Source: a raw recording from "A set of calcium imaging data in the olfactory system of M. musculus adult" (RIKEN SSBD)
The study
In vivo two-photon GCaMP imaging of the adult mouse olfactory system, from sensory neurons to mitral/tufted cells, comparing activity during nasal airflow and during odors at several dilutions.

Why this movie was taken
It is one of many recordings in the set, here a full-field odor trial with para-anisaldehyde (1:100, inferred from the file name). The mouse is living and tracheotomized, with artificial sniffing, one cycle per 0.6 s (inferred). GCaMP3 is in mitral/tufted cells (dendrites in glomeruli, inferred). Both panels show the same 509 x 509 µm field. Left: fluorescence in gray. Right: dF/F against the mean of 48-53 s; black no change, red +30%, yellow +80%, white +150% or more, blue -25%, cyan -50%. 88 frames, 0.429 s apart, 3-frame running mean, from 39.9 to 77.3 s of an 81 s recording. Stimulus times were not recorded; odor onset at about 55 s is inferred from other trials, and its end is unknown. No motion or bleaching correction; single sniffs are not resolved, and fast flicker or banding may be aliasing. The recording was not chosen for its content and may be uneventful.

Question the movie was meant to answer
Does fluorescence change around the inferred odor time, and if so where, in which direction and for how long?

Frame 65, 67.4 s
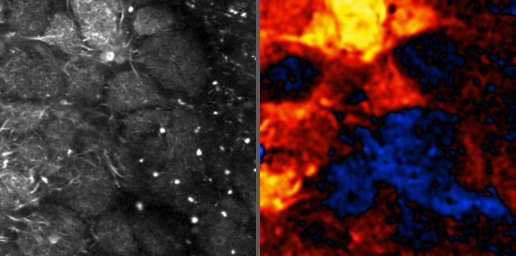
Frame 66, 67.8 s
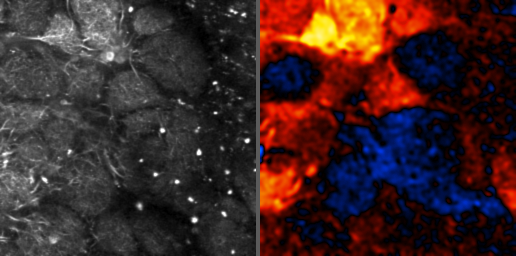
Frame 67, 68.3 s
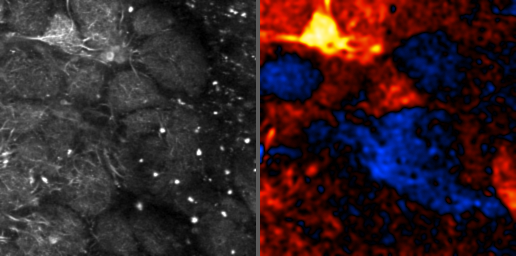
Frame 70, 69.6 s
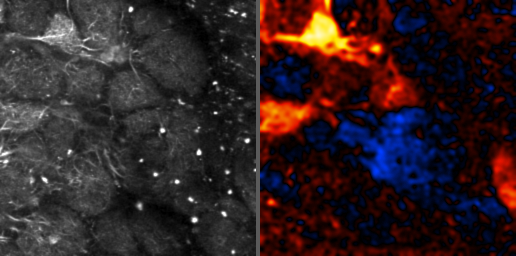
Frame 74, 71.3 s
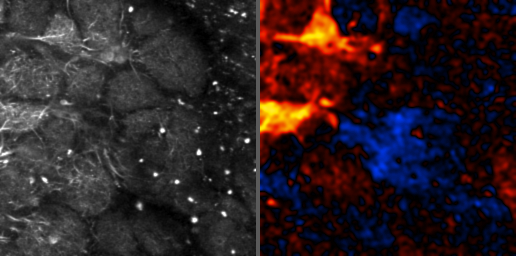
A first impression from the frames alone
An odor-excited glomerulus gains calcium again just as its neighbours collapse. Frames: this glomerulus is already raised during the odor. From 67.4 s the large upper glomerulus beside it falls steeply while the wedge climbs to a second peak at 68.7 s, then fades over several seconds. Its processes stay raised with it, and the change stops at its border. The notes report the same rise in two repeat trials; those are not on these sheets. Knowledge: mitral/tufted output depends on receptor input and local inhibition. Inference: release from inhibition is possible. So is a receptor channel driven into depolarization block or antagonism by the concentrated odor, which recovers as the odor washes through a better concentration. A true off-input is a third option. The second option predicts that the off-rise shrinks or merges with the on-response at higher dilution, which this dataset could test.

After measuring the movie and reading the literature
A smell-processing spot brightens again as odor leaves
In three of three trials with the same strong odor, one odor-excited unit of a mouse's smell center brightened a second time just as most excited units around it went dark; the cause was not tested.

The cause cannot be settled here. The needed tests (other dilutions, air-only trials, a valve or odor-sensor record, receptor-axon imaging and block of inhibition) were not available. Odor offset itself is inferred from the shared fall of most excited glomeruli at about 67-68 s.

What is seen is clear. An olfactory glomerulus pools input from one receptor type and passes it to mitral and tufted cells. The wedge-shaped one is excited during the odor, then rises again, from +0.90 to +1.64 in the main movie, as the large glomerulus beside it falls from +1.14 to +0.23. This happens in 3 of 3 trials, at about 8-14 times plateau scatter. In each trial the rise is at least three times the largest change in any of about 190 tiles before odor or on the plateau. It fills the wedge, stops at the large neighbour, and is weaker in the two processes. Three-frame averaging cannot create it, since smoothing a falling signal gives no rise. Motion and surrounding light are too small to explain it. A focus change was not tested directly.

Two parts of the first report need correcting. The second peak tops the first only in the main trial. And the wedge is not alone: 5 of 16 measured regions rise above their odor plateau in all three trials, some seconds later; 11 do not.

Why it happens is inferred. I give about 45% to a restraint that grows with odor strength and relaxes before excitation ends, whether in the bulb or in receptor neurons. Glomeruli that respond less to stronger odor are common (PMC11908152). But several measurements speak against this. Two glomeruli sagged strongly during the odor and did not rebound, so sag does not predict rebound. The wedge shows no early peak at onset. The band dips before it rises. Release by the large neighbour in particular is only a coincidence within one frame. A true off input or an airflow change at the valve remains open.

A tempting larger pattern, that activity returns in reverse order of onset, fits 3 of 4 orderable regions and is broken by the fourth in every trial. I give it 10%.

Offset responses are known: about 2% of responding glomerular regions in PMC3578271 were OFF, and PMC6397951 saw glomeruli peaking long after offset. What may be new is an offset peak on top of an odor-excited plateau, with one clear case in one field. The source paper, whose Figure S4 may show these trials, could not be read. I call it a new case of a known kind.

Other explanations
1. True off input or post-inhibitory rebound, about 25%. For: OFF glomerular regions and rebound spiking in inhibited juxtaglomerular cells are published (PMC3578271); the round glomerulus here goes from mild suppression to a rise. Against: the wedge was excited, not inhibited, before rising.
2. Delivery event at odor-off (flow or pressure change, second pulse), about 15%. For: same time in 3 of 3 trials; no valve or sensor record; the project compares airflow and odor activity. Against: a plain second pulse should raise the strongly excited glomeruli, which instead fall. A flow response in selected channels is not excluded.
3. Sequential washout with differing sensitivity, without suppression, about 10%. Against: it can prolong a signal but does not by itself raise it.
4. Motion, neuropil, spill-over or averaging, under 3%. Against: checks.
5. Sniff aliasing, about 2%. Against: the rise recurs at the same point of 3 of 3 trials and far exceeds plateau fluctuation.

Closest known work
Nearest: PMC3578271 (opened). In vivo two-photon imaging; 2% of 91 responding glomerular regions had OFF responses, and 4 of 7 inhibited neurons rebounded at odor end. Same: calcium rise locked to offset. Differs: dye imaging of juxtaglomerular cells; types tabulated separately as ON, OFF or INHIBITED; no second peak on an ON response described in the passages read. What is left as new: that two-peak form in a mitral/tufted glomerulus, 1 clear case in 1 field (the right-edge structure is a weaker second), pending the source paper.
PMC6397951 (opened): wide-field imaging, some glomeruli peak long after offset; mixed cell types.
PMC11908152 (opened): non-monotonic mitral/tufted glomeruli, modelled with lateral inhibition; no offset analysis found.
PMC8059884 (opened): diverse glutamate input, including slow return after offset; no off-peak found.
PMC3610170 (opened): apparent offset responses from sniff bursts in awake mice.
PMC4585128 (opened): peripheral adaptation; its cited Lecoq 2009 (PMC6666444) could not be opened.
PMC8127944 (opened): analysis excludes offset. PMC4219419 (opened): no match.

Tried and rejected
Averaging: a 3-frame mean of a monotone fall gives zero rise. The separately rendered dF/F panel of the same recording shows the same brightening, though it is not independent data. Motion: at most 0.15 px beside the wedge across the event; trial 9 has a 0.9 px late shift on the right side, against an effect of at most 0.07 for 2 px. Focus change in depth has no direct test; sharp borders and opposite neighbours argue against it. Neuropil, saturation, repeated frames. Rough deconvolution with an assumed 0.6 s decay suggests higher drive at the second peak, but uses display-derived values and is not relied on. Came out against my reading: sag does not predict rebound, no early wedge peak, band dip, right edge breaks the order. The first reader's idea that the wedge alone rises is rejected.

